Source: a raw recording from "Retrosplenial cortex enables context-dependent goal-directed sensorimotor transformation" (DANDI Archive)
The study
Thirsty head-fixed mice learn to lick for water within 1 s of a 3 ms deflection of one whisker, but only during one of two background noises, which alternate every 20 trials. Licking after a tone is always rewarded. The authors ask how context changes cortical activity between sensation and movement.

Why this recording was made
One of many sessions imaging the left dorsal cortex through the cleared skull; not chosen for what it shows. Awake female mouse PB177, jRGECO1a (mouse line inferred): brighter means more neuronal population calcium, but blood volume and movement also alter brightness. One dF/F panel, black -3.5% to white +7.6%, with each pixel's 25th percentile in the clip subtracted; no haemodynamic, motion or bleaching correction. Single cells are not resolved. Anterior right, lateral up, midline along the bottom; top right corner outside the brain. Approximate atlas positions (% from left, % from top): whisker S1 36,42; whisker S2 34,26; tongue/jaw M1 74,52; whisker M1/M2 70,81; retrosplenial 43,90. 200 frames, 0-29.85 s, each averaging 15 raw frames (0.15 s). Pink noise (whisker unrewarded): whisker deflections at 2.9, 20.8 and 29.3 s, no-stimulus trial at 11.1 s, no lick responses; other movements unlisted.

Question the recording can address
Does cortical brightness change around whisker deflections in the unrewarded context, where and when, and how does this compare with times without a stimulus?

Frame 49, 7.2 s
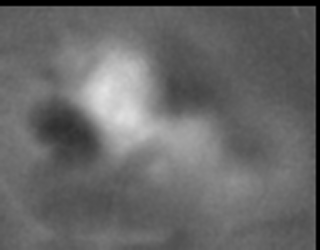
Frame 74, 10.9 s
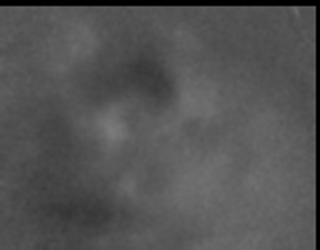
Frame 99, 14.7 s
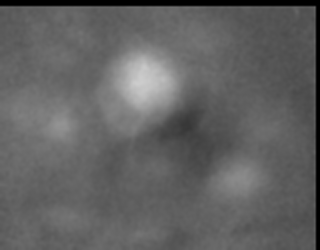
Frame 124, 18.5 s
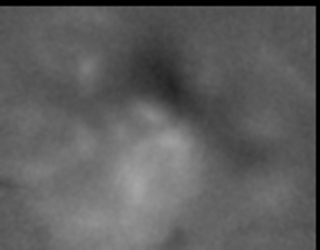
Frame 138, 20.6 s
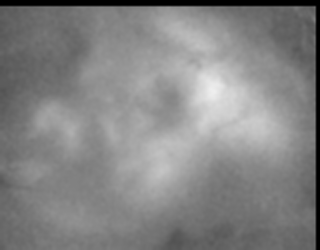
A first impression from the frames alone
The frontal partner seems to shift laterally as the sensory focus shifts from whisker toward mouth cortex. Seen: with activity centred on S1-S2 (7.2, 26.3 s), the weak frontal brightening lies medially, nearest whisker M1/M2. With the focus just anterior to S1 (12.8, 13.5, 14.7 s), a partner sits slightly more lateral. With the focus further anterior (17.0, 27.2 s), the partner lies more lateral again. When the orofacial band is active (6.8, 14.4, 25.9 s), the anterior lobe reaches tongue/jaw M1. Established: sensory and motor body maps in mouse cortex are connected in a mirrored order. Inference: ongoing activity may expose this sensorimotor map without touch. It would also mean a weak whisker-motor partner exists at 7.2 and 26.3 s, which the notes mostly discounted as diffuse. Medial brightening at 26.3 s is confounded by a midline change.

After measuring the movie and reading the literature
Touch and movement maps light up in register
In four recordings from two awake mice, as ongoing activity in touch cortex shifted from whisker cortex towards mouth cortex, the best-matched spot in frontal cortex shifted sideways in step (a third mouse showed it only weakly), consistent with a mirror-image wiring map already known from stimulation and tracing.

Three tests the claim needs could not be run: haemodynamic correction, regression on movement, and a touch map in these mice. The cause is therefore untested. Two tests came out partly against it: PB173 failed when only distant pairs were used, and the mirror determinant was significant in 3 of 5 calcium movies, not including this one (p=0.215).

What is seen is a sideways shift. As the sensory focus moves from whisker S1 towards mouth cortex, the weaker frontal focus moves laterally. At 26.25 s it lies at y=191, at 12.75-14.7 s at y=178, and at 16.95 and 27.15 s at y=147-150. Single frames are not a clean series: 7.2 s differs from 13.5 s by 4 px, and similar sensory x values at 13.5 and 27.15 s had different partners. Across 16 runs with simultaneous peaks, however, rank correlation is -0.88, and sliding a seed anteriorly moves the best frontal match steadily, also without the seconds in which vessels and midline change.

Sampling lines were drawn on this movie, so the others are the fair test. The interaction appeared in 4 of 4 other calcium movies and not in 1 tdTomato movie. With pairs at least 116 px apart it exceeded what distance alone predicts, and nearly all relocated control lines, in 4 of 5 calcium movies, from 2 of 3 mice. Event by event it was significant in 2 of 4 other movies. Global regression alone produced a false positive in tdTomato, so the specificity rests on local filtering and one control animal.

The nearest known work I opened, PMC11469677, already shows by stimulation and tracing a reflected sensory-to-motor map with slopes about 0.5-0.66. The reflected slope here, 0.50-0.70, agrees. The best explanation is that ongoing activity follows this wiring; shared movement or thalamic drive remains open. Averaging 15 frames could make sequential foci look simultaneous, but cannot by itself create a position-matched gradient; baseline subtraction cannot alter correlations.

The source paper maps pre-stimulus correlations between named areas; the passages found describe no gradient within them. A 2014 paper on spontaneous somatomotor mapping could not be opened, so priority is uncertain. What remains new is modest: ongoing activity instead of stimulation, and the anterior-to-lateral axis beyond whisker S1.

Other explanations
1. Shared movement (whisking, sniffing, jaw, paw) activates matched sensory and motor fields without direct coupling: about 35% as a contributor. For: movements unlisted, lag 0. Test needed, regression on face video: cannot be run here.
2. Blood volume, vessels or head motion: about 5%. For: no haemodynamic correction exists in these files; midline and vessels change after 22 s. Against: unchanged without 20.4-27.0 s; tdTomato null after local filtering. Against my reading: with global regression tdTomato gives 1.20, p=0.006, and one 2D fit had slope -0.47, R2 0.57. There is only one control movie, from a different mouse.
3. Spatial spread or nearest-point matching: about 4%. For: bridging brightness at 7.2 s; regressing distance out left nothing in PB177, PB177b, PB174 or PB174b (p 0.16-0.59), although that regressor is nearly collinear with map position. Against: distance-only surrogate and relocated lines, 4 of 5 movies.
4. Discrete modules rather than a continuous map: about 40%. PB177 is smooth, PB173 and PB174 blockier.
5. Processing: 15-frame averaging can merge sequential foci into simultaneous ones, so simultaneity below 0.15 s is unproven; 25th-percentile subtraction is a constant per pixel and cannot move correlations; local-background filtering can create surrounds, but raw and globally regressed data show the same gradient in the main movie (1.60, 3.64). Raw 100 Hz data are not available here.
6. Chance or reader selection: under 2% (shift nulls).

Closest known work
Nearest opened: PMC11469677 (passages; eLife 2024). Same: mouse, jRGECO1a wide-field imaging through clear skull, mirror-reflected map from somatosensory to motor cortex, slopes 0.47-0.64 anatomically and about 0.46-0.66 functionally where significant; cites Ferezou 2007, Mao 2011, Matyas 2010 for whisker somatotopy in frontal cortex. Different: optogenetic drive and tracing, not ongoing activity; barrel cortex and S2; quantifies mediolateral sensory against anteroposterior frontal position. Left as new: ongoing activity, and the anterior-sensory to lateral-frontal axis beyond whisker S1.
PMC5328594 (opened in passages): spontaneous wide-field calcium; barrel neurons linked to barrel plus motor cortex. Different: no graded mirror map in the passages seen.
PMC4909937 (opened in passages): seed maps in head-fixed mice, motor-cortex islands for hindlimb and barrel seeds. Different: coarse seeds.
PMC3556600 (opened in passages): rat SI/SII projections to a narrow MI strip; no ongoing activity.
PMC6608481 (Vanni & Murphy 2014; could not open): title reports spontaneous mapping of reciprocal somatomotor connections; may already show this.
PMC3304170 (Lim 2012; could not open): title, reciprocal relationships by ChR2 mapping.

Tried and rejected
Global signal regression as the main test: tdTomato also passes. Frontal maxima without local-background removal: in other movies drawn to the ROI edge by the orofacial band. Regressing out distance: no residual in four movies, 8.29 (p=0.006) in PB173, but collinear with the map; replaced by distance-only surrogates and relocated lines. Frontal lag: 0 in the main movie, slightly later frontal signal elsewhere, unresolved at 0.15 s. Orofacial lobe as a separate partner: dropped, continuous with the band. Claim that one 30 s clip or single frames suffice for the full mirror map: withdrawn, since the main movie's determinant has p=0.215 and single frames are not a clean series.

